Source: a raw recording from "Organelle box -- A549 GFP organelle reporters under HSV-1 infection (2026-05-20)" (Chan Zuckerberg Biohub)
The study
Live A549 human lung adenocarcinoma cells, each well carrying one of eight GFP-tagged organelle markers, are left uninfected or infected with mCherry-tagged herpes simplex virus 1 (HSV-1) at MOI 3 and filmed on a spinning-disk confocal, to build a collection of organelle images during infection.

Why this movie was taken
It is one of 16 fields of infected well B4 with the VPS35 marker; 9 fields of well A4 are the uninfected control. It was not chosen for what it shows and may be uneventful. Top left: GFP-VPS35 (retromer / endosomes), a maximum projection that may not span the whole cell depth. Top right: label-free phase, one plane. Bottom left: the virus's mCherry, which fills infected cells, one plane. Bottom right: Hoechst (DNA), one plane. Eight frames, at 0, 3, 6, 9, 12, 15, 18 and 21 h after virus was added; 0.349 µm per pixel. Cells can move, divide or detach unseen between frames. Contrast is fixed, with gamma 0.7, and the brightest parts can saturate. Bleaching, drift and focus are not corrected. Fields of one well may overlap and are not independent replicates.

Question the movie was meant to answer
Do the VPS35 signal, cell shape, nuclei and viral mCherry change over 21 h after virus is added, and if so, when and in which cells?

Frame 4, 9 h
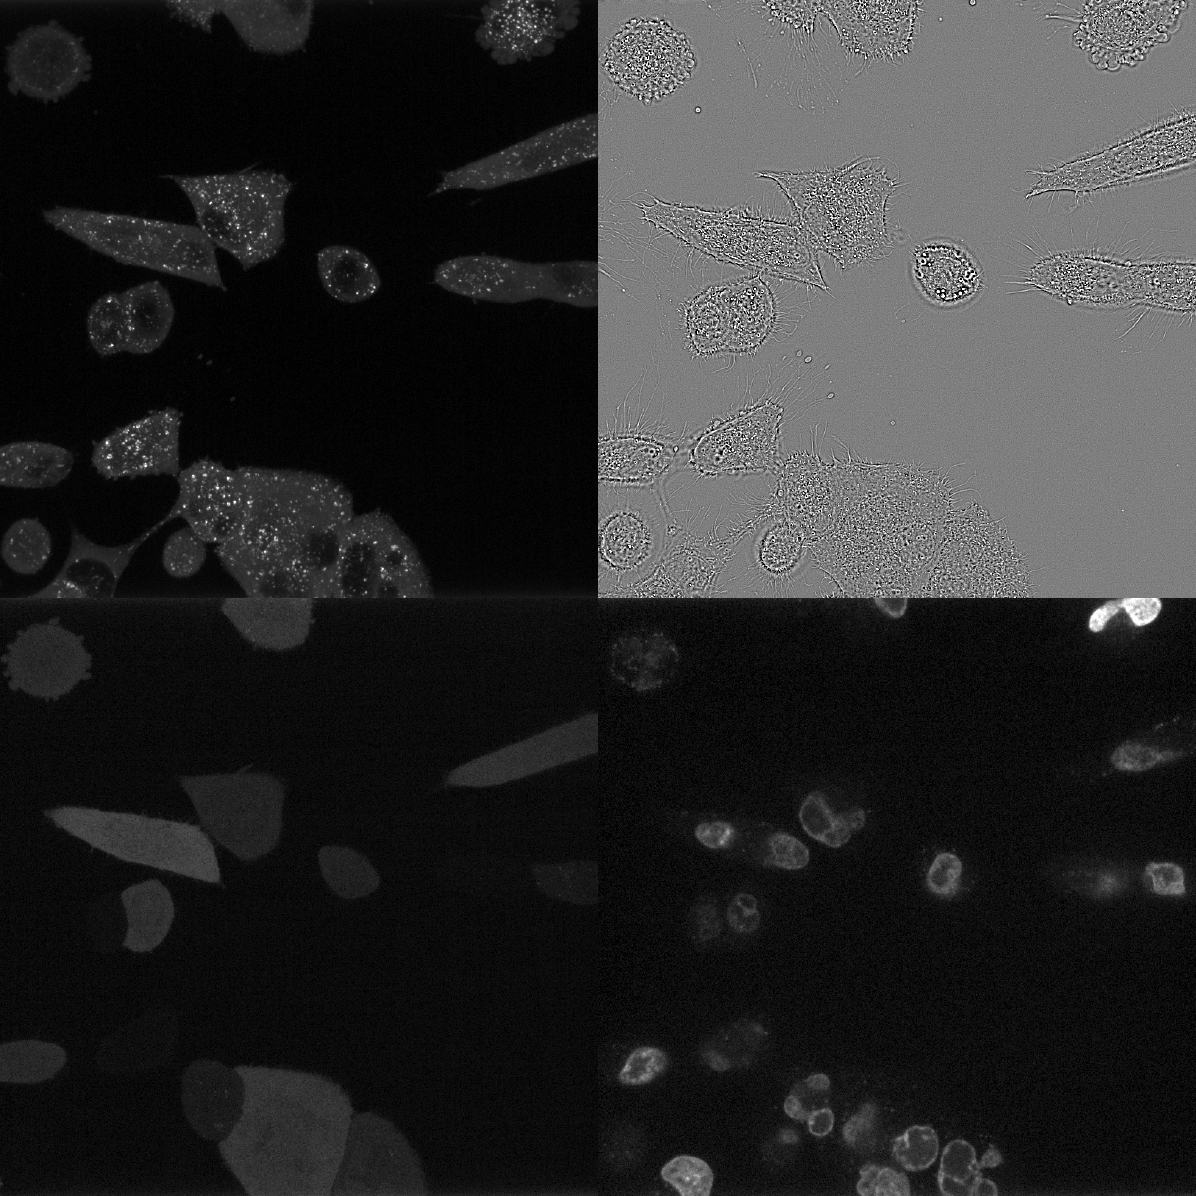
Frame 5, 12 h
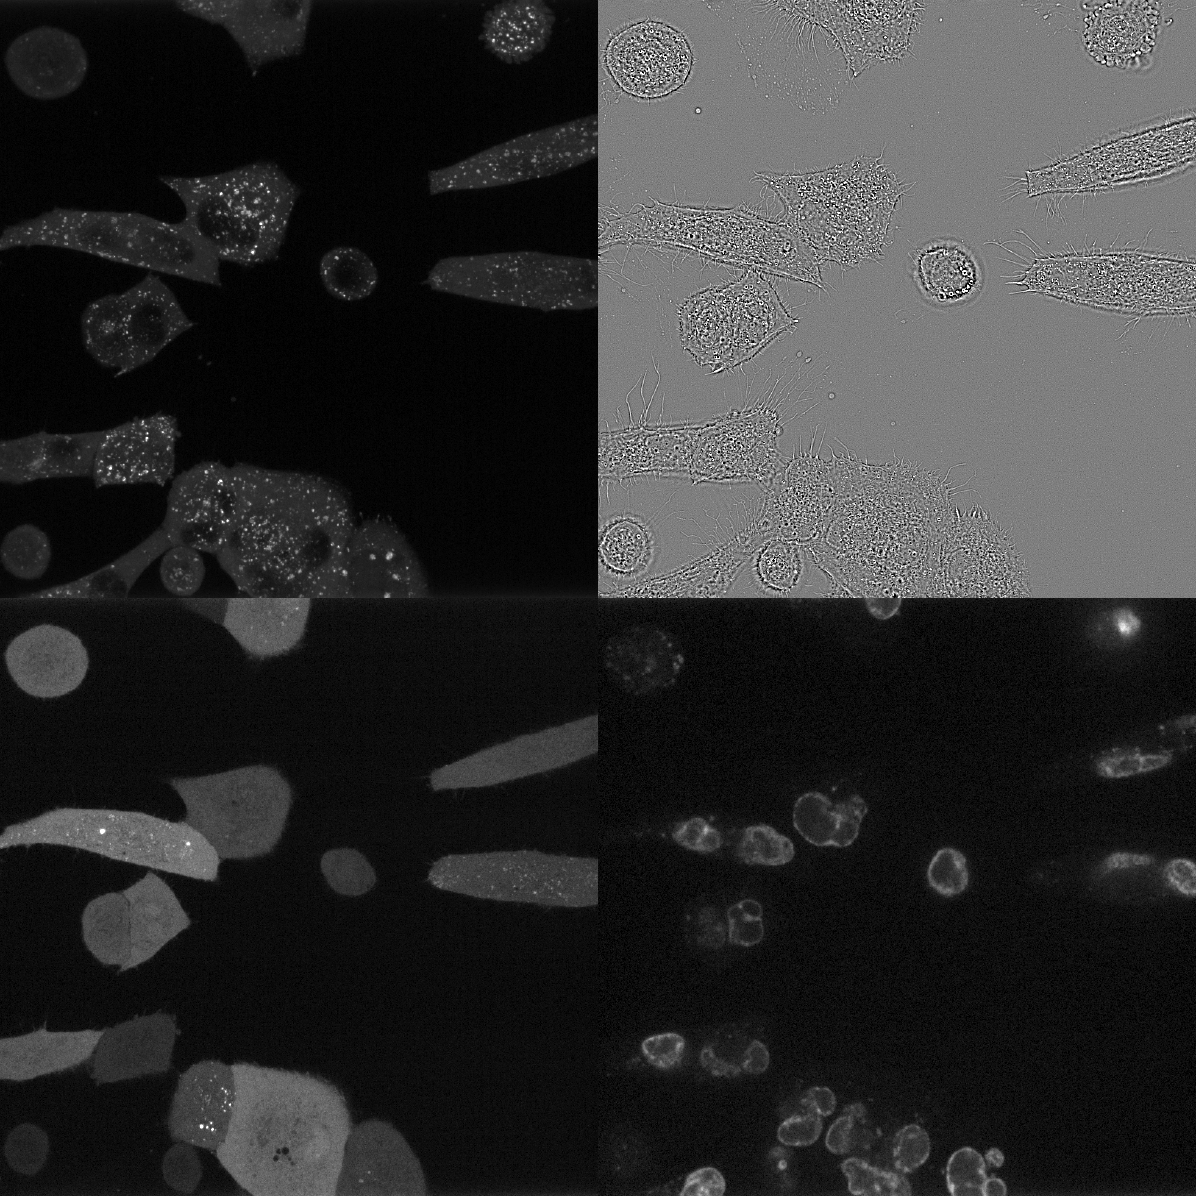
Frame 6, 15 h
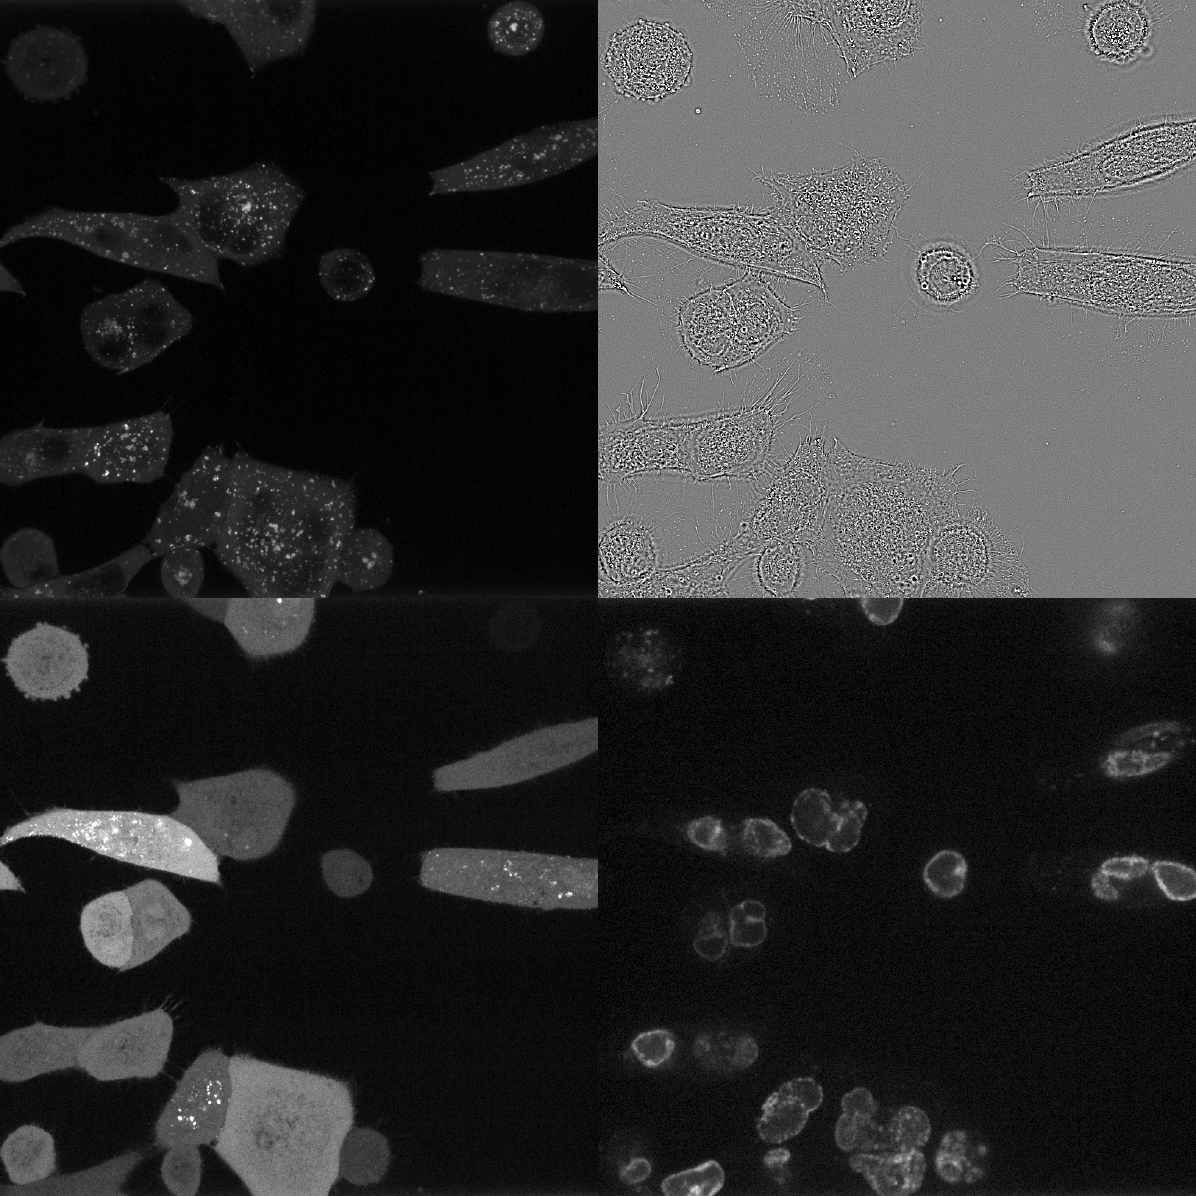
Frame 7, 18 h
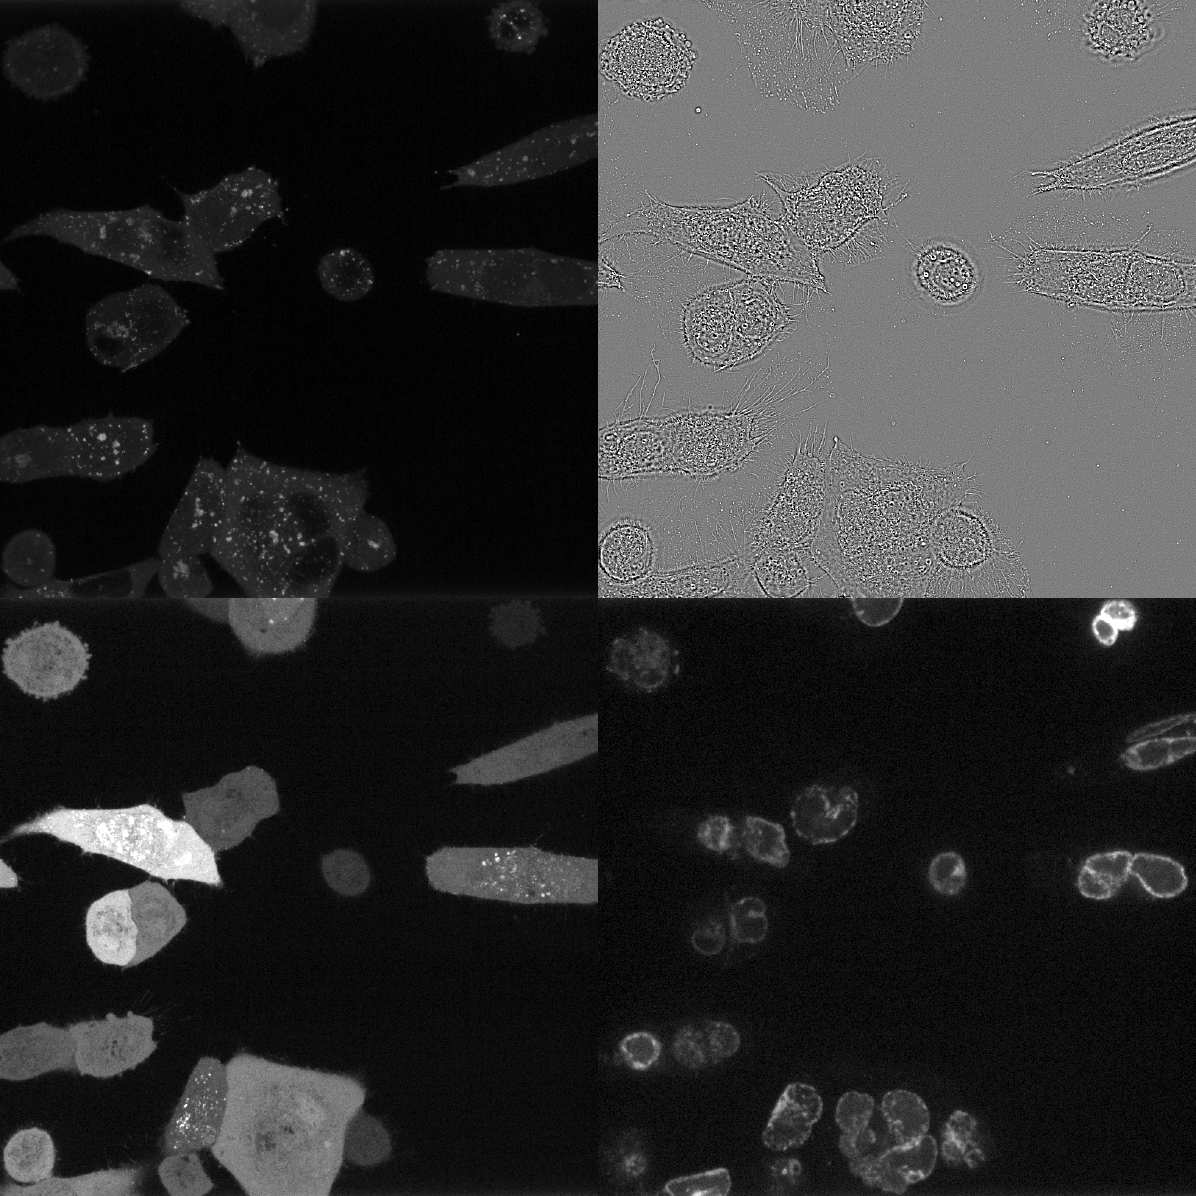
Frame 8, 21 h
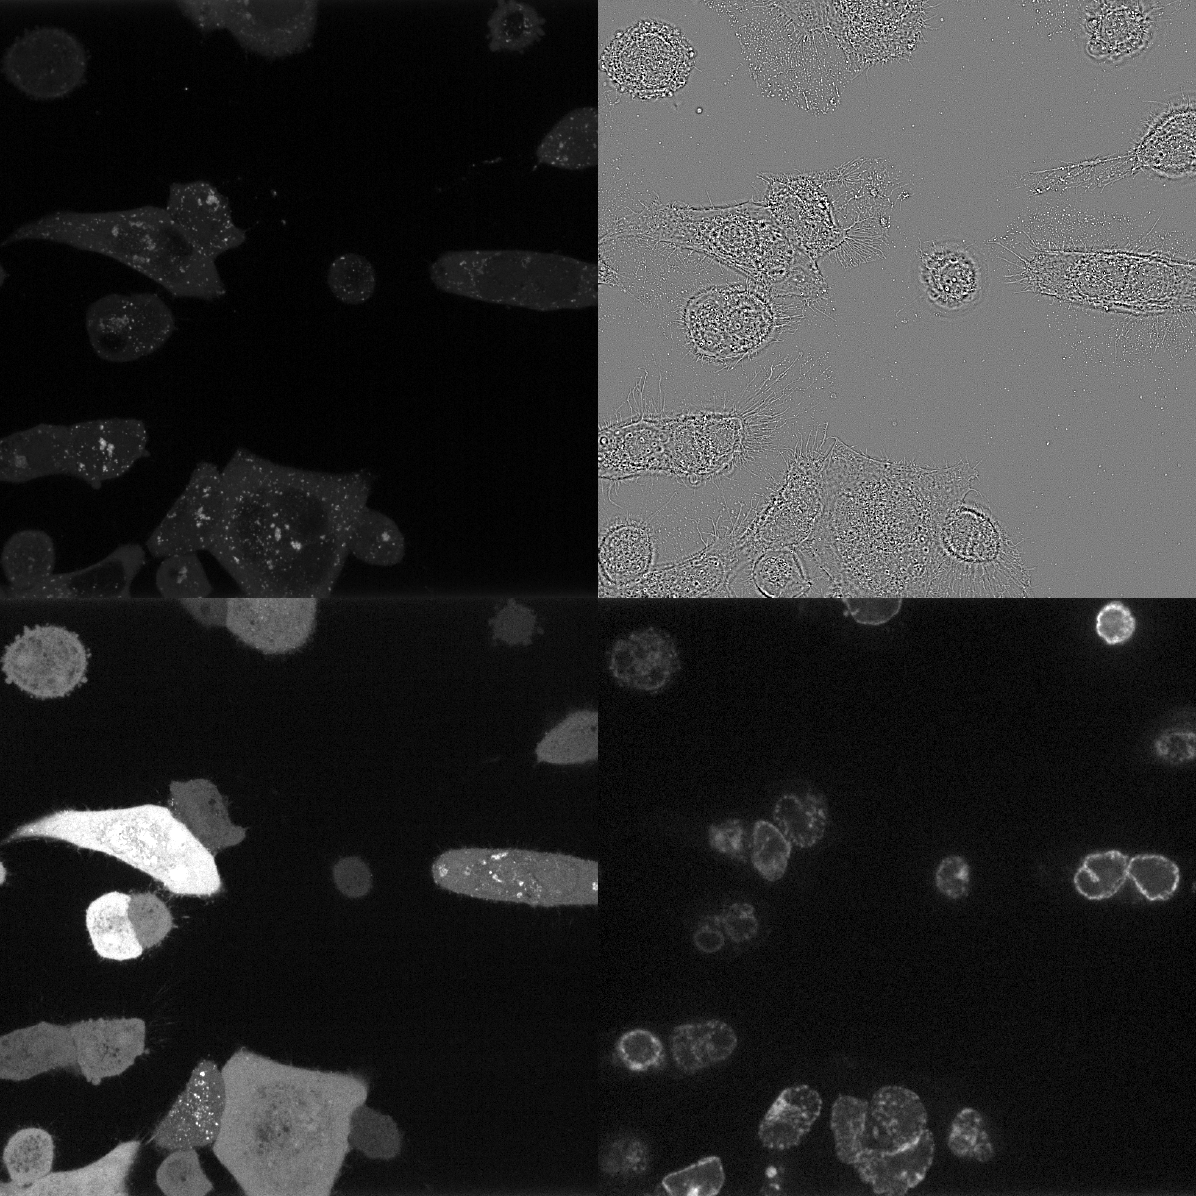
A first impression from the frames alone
The half that expresses viral mCherry later ends up about twice as bright as the half that started first. Seen: at 9 h one half is clearly mCherry-positive and the other is barely above background. By 15 h the late half has overtaken, and by 21 h it is about twice as bright, with a sharp step between them throughout. The two cells share medium, time and contact, so onset time and final viral output are separable here. Inference: genome number, host cell state or translation capacity sets the slope independently of the lag. The first cell may instead have entered shutoff, or the second may have received a larger dose by cell-to-cell spread. Rounding changes how much of each half one plane samples, but a reversal this large is unlikely to be thickness alone.

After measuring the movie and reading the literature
A late-starting infected cell outshines its early-starting neighbour
In one pair of touching herpes-infected cells, the cell that switched on the virus's red reporter about two to three hours later ended about twice as bright; such overtaking was seen in 99 of 351 cell pairs (8 of 29 touching), an exception to a weak rule that earlier starters end brighter.

Three decisive tests could not be run here: total mCherry through the cells' depth, counting founding genomes, and tracing spread between cells. The result is therefore about concentration in one plane, and the cause is open.

Two A549 cells lie pressed together below the central spindle. The right one switches on viral mCherry at about 6.8 h, the left at about 9.2 h, interpolated from 3 h frames. At 9 h the left has a tenth of the right's signal; by 15 h it is about 1.4 times brighter and by 21 h 2.1-2.4 times, with display gamma undone and background removed. Saturation in the left at 21 h only understates this. The reversal holds in cytoplasm and nucleus separately, and at 6 and 9 h after each cell's own onset. The first reader's observation is confirmed in this one pair.

Could a single plane have produced it? Probably not. The left edge is already sharp at 9 h, and from 15 to 21 h its Hoechst ring does not brighten while its mCherry rises 1.9-fold. Against this reading, the left nucleus is hazy at 9-12 h, height was not measured, and a core patch showed up to 1.7-fold more projected GFP on the left; in cytoplasm alone that excess disappears. The summed-signal gap at 21 h is inflated by the right cell's shrinkage.

Seen: a steeper rise in the late cell and levelling in the first. Untested: shutoff or damage, genome number, host state and later dose. Neighbour spread is not needed, since 9.2 h falls within the usual range of onsets.

The claim that onset and output are separable is only partly right. Late cells overtake early ones in 99 of 351 same-field pairs from four fields of one well, against 43% expected by shuffling. Across 66 cells, earlier onset goes with higher 21 h brightness (rho -0.43), more strongly at 15 h (-0.71). Within this field and B_4_11 alone the link is weak and not significant. Touching pairs reverse no more often, 8 of 29. Some reversals arise because early cells have levelled off while late ones still rise. The one uninfected field opened has no such signal.

No paper comes with the record. PMC5671993 already says that HSV-1 onset correlates with, but does not always indicate, expression level; PMC5676043 measures variable lag, slope and total; PMC5161387 finds relative brightness mostly kept. What remains is a clear example, not a new principle.

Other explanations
1. Focus, height or rounding: about 5% as main cause. For: single plane; left nucleus hazy at 9-12 h; height unmeasured; core-patch GFP was up to 1.7x higher on the left at 12-15 h. That excess is absent from cytoplasm-only GFP (left/right 0.77-0.93), consistent with the right patch lying over a GFP-poor nucleus. Against: the left outer edge is at least as steep as the right, relative to brightness, at every time from 9 h; left Hoechst p99 is 106, 94, 93 from 15-21 h while its mCherry rises 1.9x. 2. Early cell slowed by shutoff or damage: about 45% as a contributor. For: plateau, shrinkage, and across cells later starters rise more from 15-21 h (rho 0.48). Against as sole cause: late slope 83/h at 12-15 h is twice the early cell's best 41/h. 3. Bigger later dose by spread: about 15%; contact and later onset fit, but 9.2 h lies in the field-wide onset quartiles 6.1-9.4 h. Untested. 4. More founding genomes in the late cell: about 30%; untested, and would usually shorten lag. 5. Bleaching, scaling, saturation: under 3%. 6. Reporter passing between cells: opposed by the sharp step. Rivals 2-4 can coexist.

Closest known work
Nearest: PMC5671993 (passages opened), HSV-1 mCherry live imaging in single Vero cells: onset 'is not always indicative of the levels of expression' though the two correlate (its Supplementary Figure 3, cited in text, not seen). Same as our population result; differs in cell type and 10 h duration. PMC5676043 (opened): HSV-1 cyan reporter; per-cell lag, slope and total with CVs 0.34, 0.74, 0.88; about 10% of cells slow or stop, largely explained by division. PMC5161387 (opened): HSV-1 mCherry to 16 h; relative brightness mostly kept, under 10% switching between lowest and highest groups at MOI 100, less distinct at MOI 10; brightness correlates with replicating genome number. PMC11347022 (opened): vaccinia; start time uncorrelated with slope or maximum. PMC10901367 (opened): HSV-1 onset earlier at higher dose. Left as new: only this A549 example in a touching pair and its count, no new principle.

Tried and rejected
Automatic watershed over whole fields merged touching cells and split granular ones; replaced by hand-placed 11x11 px patches, which are approximate. One misplaced point (B_4_7 cell F, 15 h) and one blebbed cell (B_4_11 cell O) were removed. Touching pairs were hand-picked, so 8 of 29 may carry selection; two further listed pairs had the same onset. Onset threshold 40 instead of 20 left the result unchanged (87 of 346 reversed, rho -0.46). The nuclear masks in a check are rough. The shuffle p value ignores shared cells and overlapping fields. Only 3 of the 15 other infected fields were available, all opened; 1 of 6 listed controls opened.

